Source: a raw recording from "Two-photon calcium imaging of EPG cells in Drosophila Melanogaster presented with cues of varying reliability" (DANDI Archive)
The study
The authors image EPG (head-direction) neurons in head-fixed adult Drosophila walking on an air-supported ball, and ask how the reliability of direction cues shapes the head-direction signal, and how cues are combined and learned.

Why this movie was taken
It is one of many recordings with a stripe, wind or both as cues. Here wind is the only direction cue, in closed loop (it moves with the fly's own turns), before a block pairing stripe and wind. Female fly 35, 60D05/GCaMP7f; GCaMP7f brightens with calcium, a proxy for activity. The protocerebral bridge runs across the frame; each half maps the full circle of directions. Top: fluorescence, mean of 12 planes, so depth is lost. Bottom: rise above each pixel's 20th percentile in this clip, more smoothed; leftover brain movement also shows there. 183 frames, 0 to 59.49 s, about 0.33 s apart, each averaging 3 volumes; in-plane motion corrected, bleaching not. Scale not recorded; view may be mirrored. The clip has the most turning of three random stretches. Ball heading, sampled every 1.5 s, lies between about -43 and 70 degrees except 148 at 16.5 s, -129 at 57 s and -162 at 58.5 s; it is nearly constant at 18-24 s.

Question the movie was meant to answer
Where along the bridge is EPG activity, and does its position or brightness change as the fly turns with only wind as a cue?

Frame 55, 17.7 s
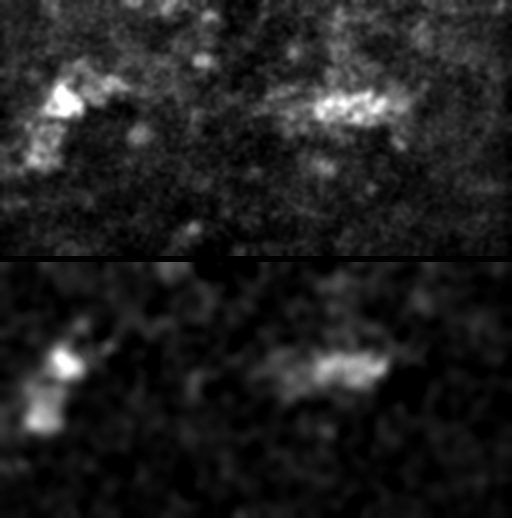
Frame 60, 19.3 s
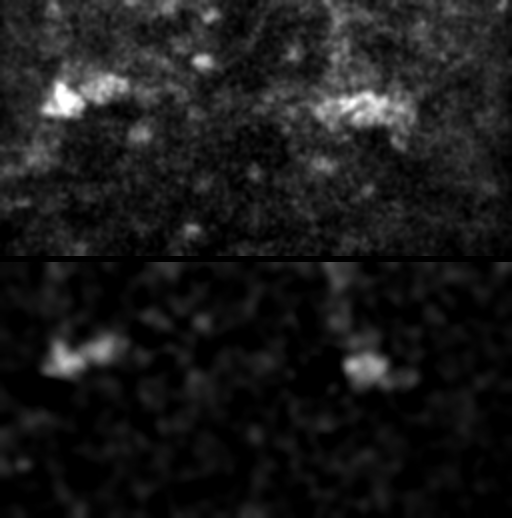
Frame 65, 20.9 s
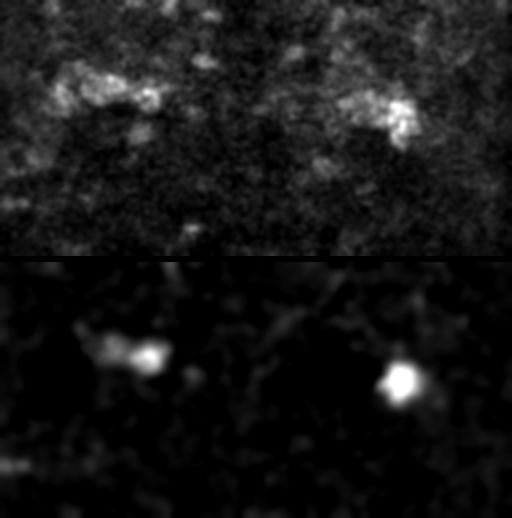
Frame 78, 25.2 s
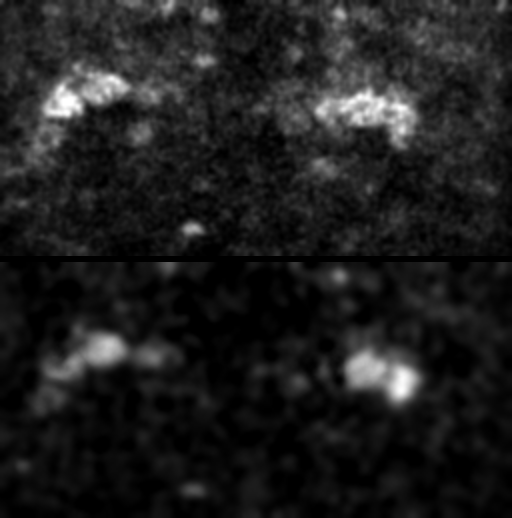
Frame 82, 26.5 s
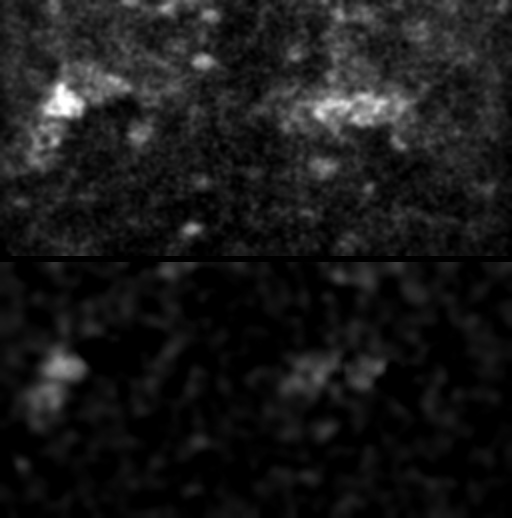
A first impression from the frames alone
Bump shifts and stays shifted for over three seconds while ball heading is constant, at a location it had visited earlier. Seen: at 20.3 s both copies move about one to two glomeruli in matched directions and hold until about 24 s, although sampled heading is nearly constant at 18-24 s. The same glomeruli were occupied at 11.4-12.7 s, also at steady sampled heading, before the bump returned. Inference: repeated use of one alternative location suggests a second preferred offset or an uneven attractor, rather than random drift; a delayed wind correction after the large excursion could also do it. Slight brain movement starts around 20.5 s, but would not easily move both copies in step.

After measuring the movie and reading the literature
Fly's compass shifts while ball heading stays constant
In one fly with only wind as a guide, the brain's compass signal swung about a quarter turn and stayed there for about four seconds although the sampled ball heading barely changed, in much the same place as a shorter shift eight seconds earlier.

What cannot be tested comes first: walking speed, full-rate heading, the wind log, fly video and the rest of the block were not available. Standing and every cause below are therefore inference.

EPG neurons form an internal compass whose activity peak, the bump, appears once in each half of the protocerebral bridge. In this wind-only clip it usually followed the fly's turns (r = -0.70). After a large turn at 16.5 s it drifted past its usual place, stepped at 20.3 s and held until 24.2 s, about 90 degrees from its position just before. Sampled ball heading was -6, -6, -6 and -1 degrees from 19.5 to 24 s. Both halves moved together (0.97). The same pattern had appeared at 11.1-12.7 s (r 0.99), with one heading sample to support it. The observation stands at any lag from 0 to 0.6 s. Slight brain movement accompanied the later event but not the earlier one. Averaging planes and volumes could blur the step's speed, but is unlikely to make matched exchanges in both halves.

The count is narrow: 2 of 6 constant-heading intervals in this fly's clip, against 0 of 27 in four other usable clips, including 0 of 4 in the only other testable wind clip. That clip shows large offset changes, but mostly while heading changed.

The first reader proposed a second preferred offset. Two visits cannot establish this: two random excursions would agree this well 8 to 16% of the time, bump position forms one broad peak, and a similar pattern occurs during a real turn. The nearest study, in darkness, found no apparent stereotyped resting positions (PMC11537979).

I favour an ordinary slip of a loosely anchored compass, at about 0.5. I had thought a low-activity state was part of the cause. Fluorescence was indeed low in both events, but elsewhere in the clip it does not track offset error (r about 0), so that part is withdrawn. The orderly return to one place, and the end of the earlier visit without much turning, also speak against simple drift. Overshoot after the 16.5 s turn may have contributed to the later event. A false wind signal, for instance from antennal grooming, remains possible.

Any wind-versus-stripe contrast here is confounded with fly, order and time; the source paper finds the two cues equally accurate on average and leaves immobile moments out of its accuracy measure. Drift and offset shifts of EPG neurons without a strong cue are known (PMC5440168). What is left as new is one example. Full-rate offset over the whole block, split by walking speed and set against the wind log, would decide.

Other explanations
1. Overshooting return after the 16.5 s excursion, about 0.13. For: phase ran from about 20 deg (16.7-17 s) through 108 (18.0) and 165 (19.9) to 240. Against: no such excursion in the samples before the earlier visit.
2. Second preferred offset or uneven attractor (first reader), about 0.12. For: offsets match (+100 versus +80 to +110) and patterns correlate 0.99. Against: n = 2 visits; two random excursions beyond 60 deg agree within 10 deg by chance 8% of the time, or 16% if both go to the same side; position histogram is one broad peak with tails; a similar pattern occurs in a real turn (r 0.81). PMC11537979 found no apparent stereotyped resting positions in darkness.
3. False wind signal, for example antennal grooming or changed air flow, about 0.12. For: wind only, reversible, same place, brain movement in the later event. Against: no brain movement in the earlier one. Untested, no video or wind log.
4. Unsampled turn or ball-tracking fault, about 0.08. For: heading known every 1.5 s; the earlier visit has one sample. Against: three samples in the later hold.
5. Brain motion or projection artefact, about 0.02. Against: abrupt matched exchange in both halves; same pattern without movement at 11.3-12.8 s.

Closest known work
PMC11537979 (opened in passages): nearest. Measures EPG bump drift while flies stand in darkness; strongly peaked at zero, no apparent drift to discrete orientations. Same: bump at rest on a ball, and the uneven-attractor question. Differs: darkness, ellipsoid body, many trials. Left as new here: only one wind-cue example of two roughly 90 deg shifts to a matching place.
PMC12321575 (opened in passages; source paper): same dataset; offset variability in aggregate, no single event found.
PMC5440168 (opened in passages): E-PG bump drifts from heading in darkness, with larger low-frequency shifts, cited to Seelig and Jayaraman 2015. Same: offset shifts without a strong cue. Differs: no wind; passages read do not tie shifts to standing.
PMC10060160 (not opened, abstract): mouse head-direction drift without referents; other species.

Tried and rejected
Low activity as the driver: r between fluorescence and offset error is -0.38 to -0.45 with the two events and about 0 without them; dropped.
In-plane motion: static patches under 0.2 px; the whole-frame -0.5 px estimate is pulled by the bump.
Out-of-plane motion: gradual, absent in the earlier visit. Soma1 correlates -0.30 with bump position outside the events, so a small effect on brightness remains possible.
Projection and averaging: a frame is the mean of 12 planes and 3 volumes (about 0.33 s), so depth mixing is possible and a faster glide cannot be told from a step. The clip was chosen for most turning and covers about a tenth of the block, so rates do not generalise. The lower panel's percentile baseline was not used for measurement.
Choice of lag: events survive 0, 0.3 and 0.6 s; the other large deviations do not all survive.
Two clear offset clusters: not seen.
First registration attempt failed and was repeated.

